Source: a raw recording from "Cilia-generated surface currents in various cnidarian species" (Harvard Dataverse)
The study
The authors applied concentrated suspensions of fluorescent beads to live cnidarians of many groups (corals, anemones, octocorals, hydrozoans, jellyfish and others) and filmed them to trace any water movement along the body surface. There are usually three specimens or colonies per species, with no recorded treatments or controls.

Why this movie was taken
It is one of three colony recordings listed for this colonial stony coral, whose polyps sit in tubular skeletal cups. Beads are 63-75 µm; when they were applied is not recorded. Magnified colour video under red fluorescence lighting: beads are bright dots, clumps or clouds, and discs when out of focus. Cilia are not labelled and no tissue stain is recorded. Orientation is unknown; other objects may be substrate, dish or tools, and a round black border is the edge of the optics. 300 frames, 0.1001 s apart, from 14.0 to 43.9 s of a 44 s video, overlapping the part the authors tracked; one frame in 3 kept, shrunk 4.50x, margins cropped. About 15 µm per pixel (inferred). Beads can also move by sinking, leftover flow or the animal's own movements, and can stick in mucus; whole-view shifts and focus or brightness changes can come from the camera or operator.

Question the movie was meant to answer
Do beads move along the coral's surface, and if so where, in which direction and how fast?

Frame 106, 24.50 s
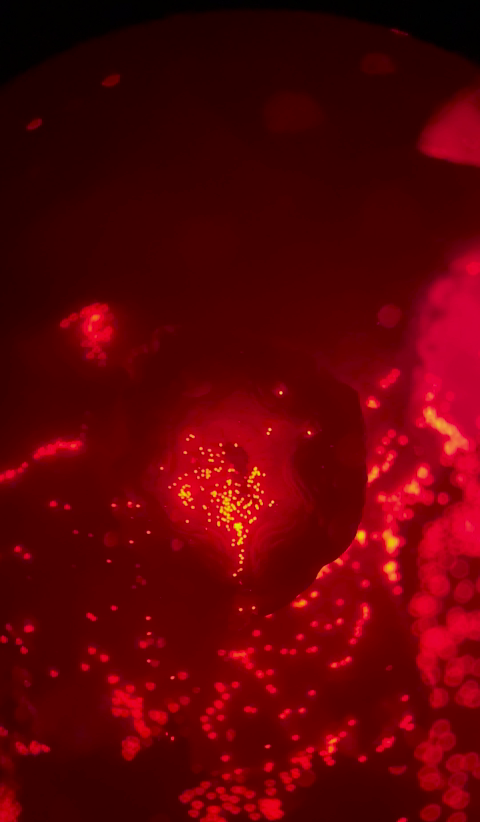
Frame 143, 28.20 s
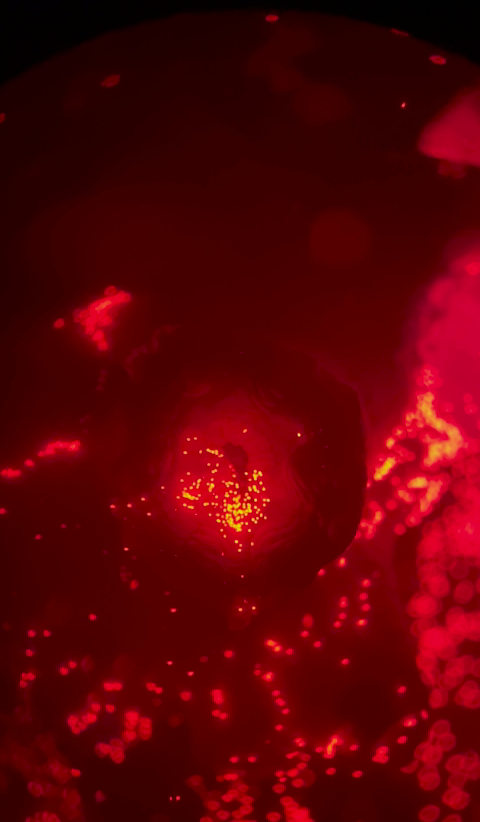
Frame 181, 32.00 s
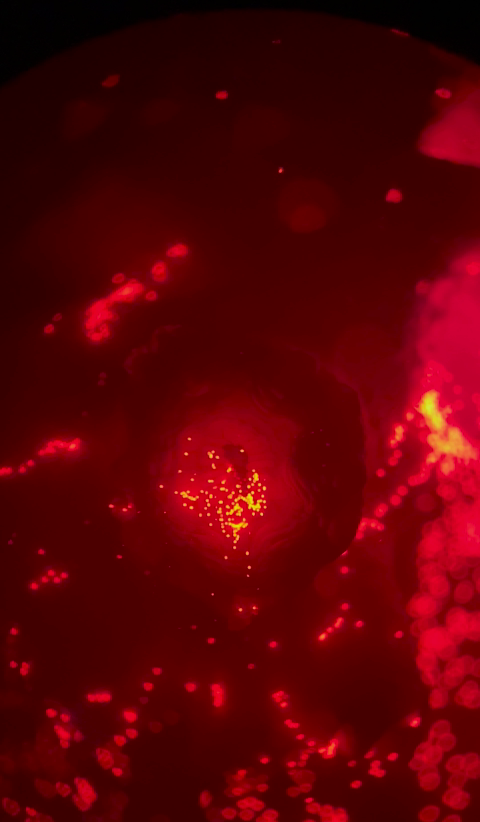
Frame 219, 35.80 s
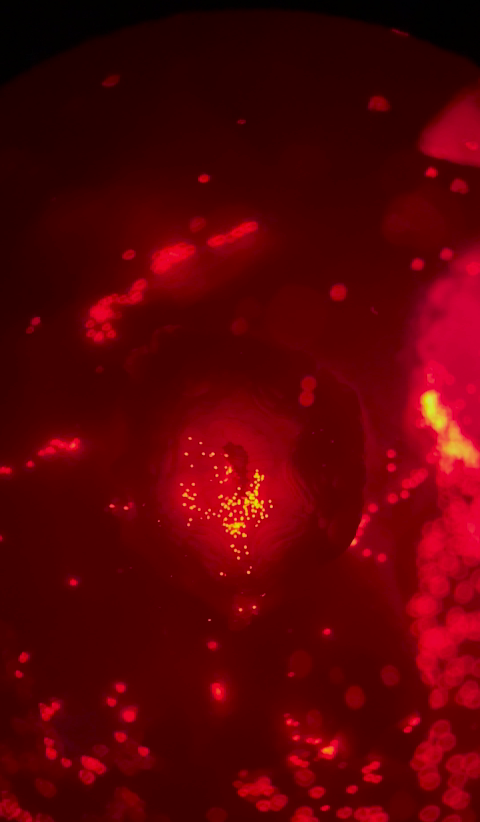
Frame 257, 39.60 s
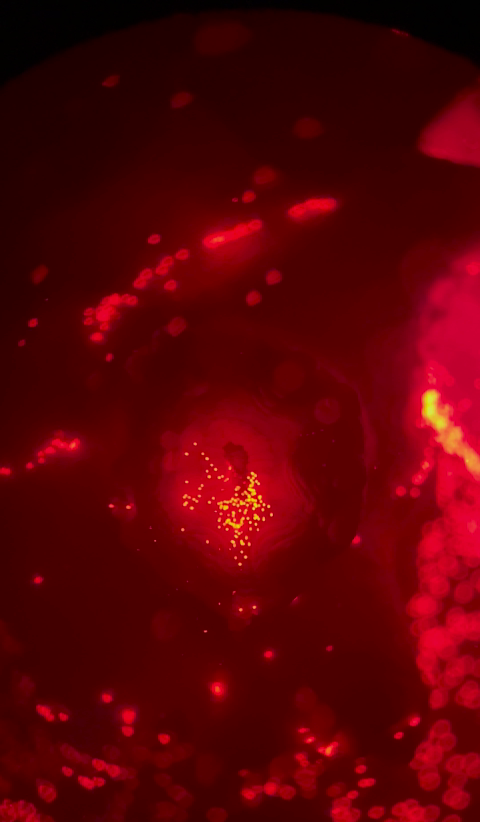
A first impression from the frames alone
The stream beside the polyp does not visibly decay and keeps one path for about 20 s after the jet. Bead trains pass along the rim at about 0.4-0.5 mm/s at 24-32 s. Between about 36 and 44 s, isolated beads from the emptied water turn into the same corridor, and at least one appears to speed up as it approaches. The distant clump chain also still moves at about 0.4 mm/s at the end. Inward movement on the disc fades over the same period. A spent jet alone should slow, so a sustained driver is worth considering: cilia on columns or coenosarc, lamp-driven convection, or circulation of the whole dish.

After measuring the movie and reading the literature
Steady bead stream beside a sun-coral polyp
Beads beside a sun-coral polyp kept following one fixed path at about a third of a millimetre per second for some 20 seconds after a pipette puff, slowing little if at all, so something seems to keep that water moving, possibly the coral's beating cilia, though no test here shows what.

What drives this stream is untested: no cilia arrest, dimmed lamp or bare skeleton exists in these files. What can be checked is whether it fades like a spent puff.

A puff enters the view at the start. Tracking beads and comparing speeds within the same small patches, the stream beside the polyp changed by -8% per 20 s (95% range -17 to +4; 216 tracks), while an imposed 20 s decay was recovered at -64%. Median speeds in successive 8 s blocks were 0.343, 0.327 and 0.321 mm/s. About 24 of 26 patches kept their direction. Several results point to mild slowing: -11% in the middle, -30% at the exit where beads pile up, three of nine alternative fits excluding zero, and a second detector falling to 0.256 mm/s over the last 8 s, from 14 tracks. 'No strong decay' is safe; 'no decay' is not.

The typical speed is a third of a millimetre per second, below the first reader's 0.4-0.5. Nor do all late beads join: out-of-focus discs cross over polyp and gap the opposite way (19 of 42 straight tracks in frames 220-300), and 3 of 17 late corridor tracks run against the stream.

The movie labelled colony #3 shows the same scene, probably filmed later. It repeats the gap stream in about 36 of 39 patches at a speed ratio of 0.97, although some of its overlying beads move up-left. It is a repeat of the flow, not of the animal, and its chain and left streams slowed by 23-26% per 20 s. A different polyp, colony #1, has rim streams at about 0.13 mm/s without clear decay. So two scenes in all.

Leftover motion in a narrow gap should die in under a second (estimate), so continuous driving is the best reading. Local cilia are favoured at about 65%. Circulation of the whole dish (15%) is disfavoured by the opposite overlying beads but lasts long enough to matter; lamp convection (15%) can give two opposite layers and stays open. Reported sinking, under 0.17 mm/s, is too slow. Fading disc motion (-32%) may just be beads heaping up.

The source paper (PMC13111671) reports strong surface currents in Tubastraea, 'rather confined to individual large polyps', and no flow joining several polyps in such corals. In the parts I read I found nothing on this gap stream or its persistence; figures could not be seen. It is a new case of a known kind, more interesting only if cilia drive it and the right-hand structure is a living neighbour polyp.

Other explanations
Spent jet acting alone in the gap: under 5%. It predicts strong decay and jet-dependent paths; neither is seen in the corridor.
Whole-dish circulation forced through the gap: about 15%. Water 1-2 cm deep has a viscous time of about 10-40 s (estimate), so 20 s is not long enough to rule it out, and slowing outside the corridor in the repeat fits it. Against: the overlying beads run the opposite way in main and another way in the repeat while the corridor does not change.
Lamp or thermal convection: about 15%. Steady, repeats in the same set-up and gives opposite flow at two depths. Against: overlying direction differs between recordings. Untestable here.
Sinking or sliding down slopes: under 5%. The authors report sinking below 1 cm per min (0.17 mm/s), slower than the stream, and directions diverge.
Tracking or survivor bias: low but not zero. Slow beads (below 0.09 mm/s) were 0-4% of corridor samples at all times. The first-link limit of 5 px per frame (0.75 mm/s) could hide very fast early beads; corridor speeds mostly stayed under 0.55 mm/s.
Fading disc motion as loss of drive: unproven; beads gather in a heap there.

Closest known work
PMC13111671 (opened, partly read; source paper) is nearest: same species and movies, currents attributed to cilia. Left as new: the measured near-constancy of a stream outside the oral disc, its repeat after a second application, and the opposite-running beads over it. PMC7200650 (opened, passages): Porites lutea, cilia-driven stationary vortices near tissue that are absent when cilia are arrested; same in steady local ciliary drive, differs in scale (0.2-0.5 mm vortices) and species, and has the control missing here. PMC13319206 (opened, passages): black corals, ciliary surface and internal flow; differs in group and pattern. PMC12377810 (abstract only): flow towards pulsating corals, driven by pulsation. Bouderlique et al. (reference 10 of the source paper) on surface flows in reef-building corals is likely the closest for flow between polyps, but the search did not return it, so it is a lead only.

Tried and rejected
Simple survivor bias: slow corridor beads were 0-4% throughout. Other cell sizes and thresholds: all 9 fits gave -6 to -12% per 20 s, of which 3 (all 12-px cells) had CIs just excluding zero. Treating 'colony #3' as an independent colony: rejected by registration. A size-based split mixed overlying beads with the stream and gave no clear direction; straight tracks by direction separated them better. Exit slowing (-30%) was put down to beads piling up, which is an inference. Frames 10-60 were too imprecise.
Could the data handling have produced it? The view is a flat projection, so depth is unknown, vertical motion is missed and layers overlap; some slow or opposite beads may be at other depths. Scale and frame rate (29.97 per second in the record, 24 in the paper's Methods) affect absolute speeds by a common factor but not the change over time. The excerpt stops at 43.9 s, so persistence beyond it is untested. Keeping one frame in three does not produce a constant speed at about 2 px per frame.

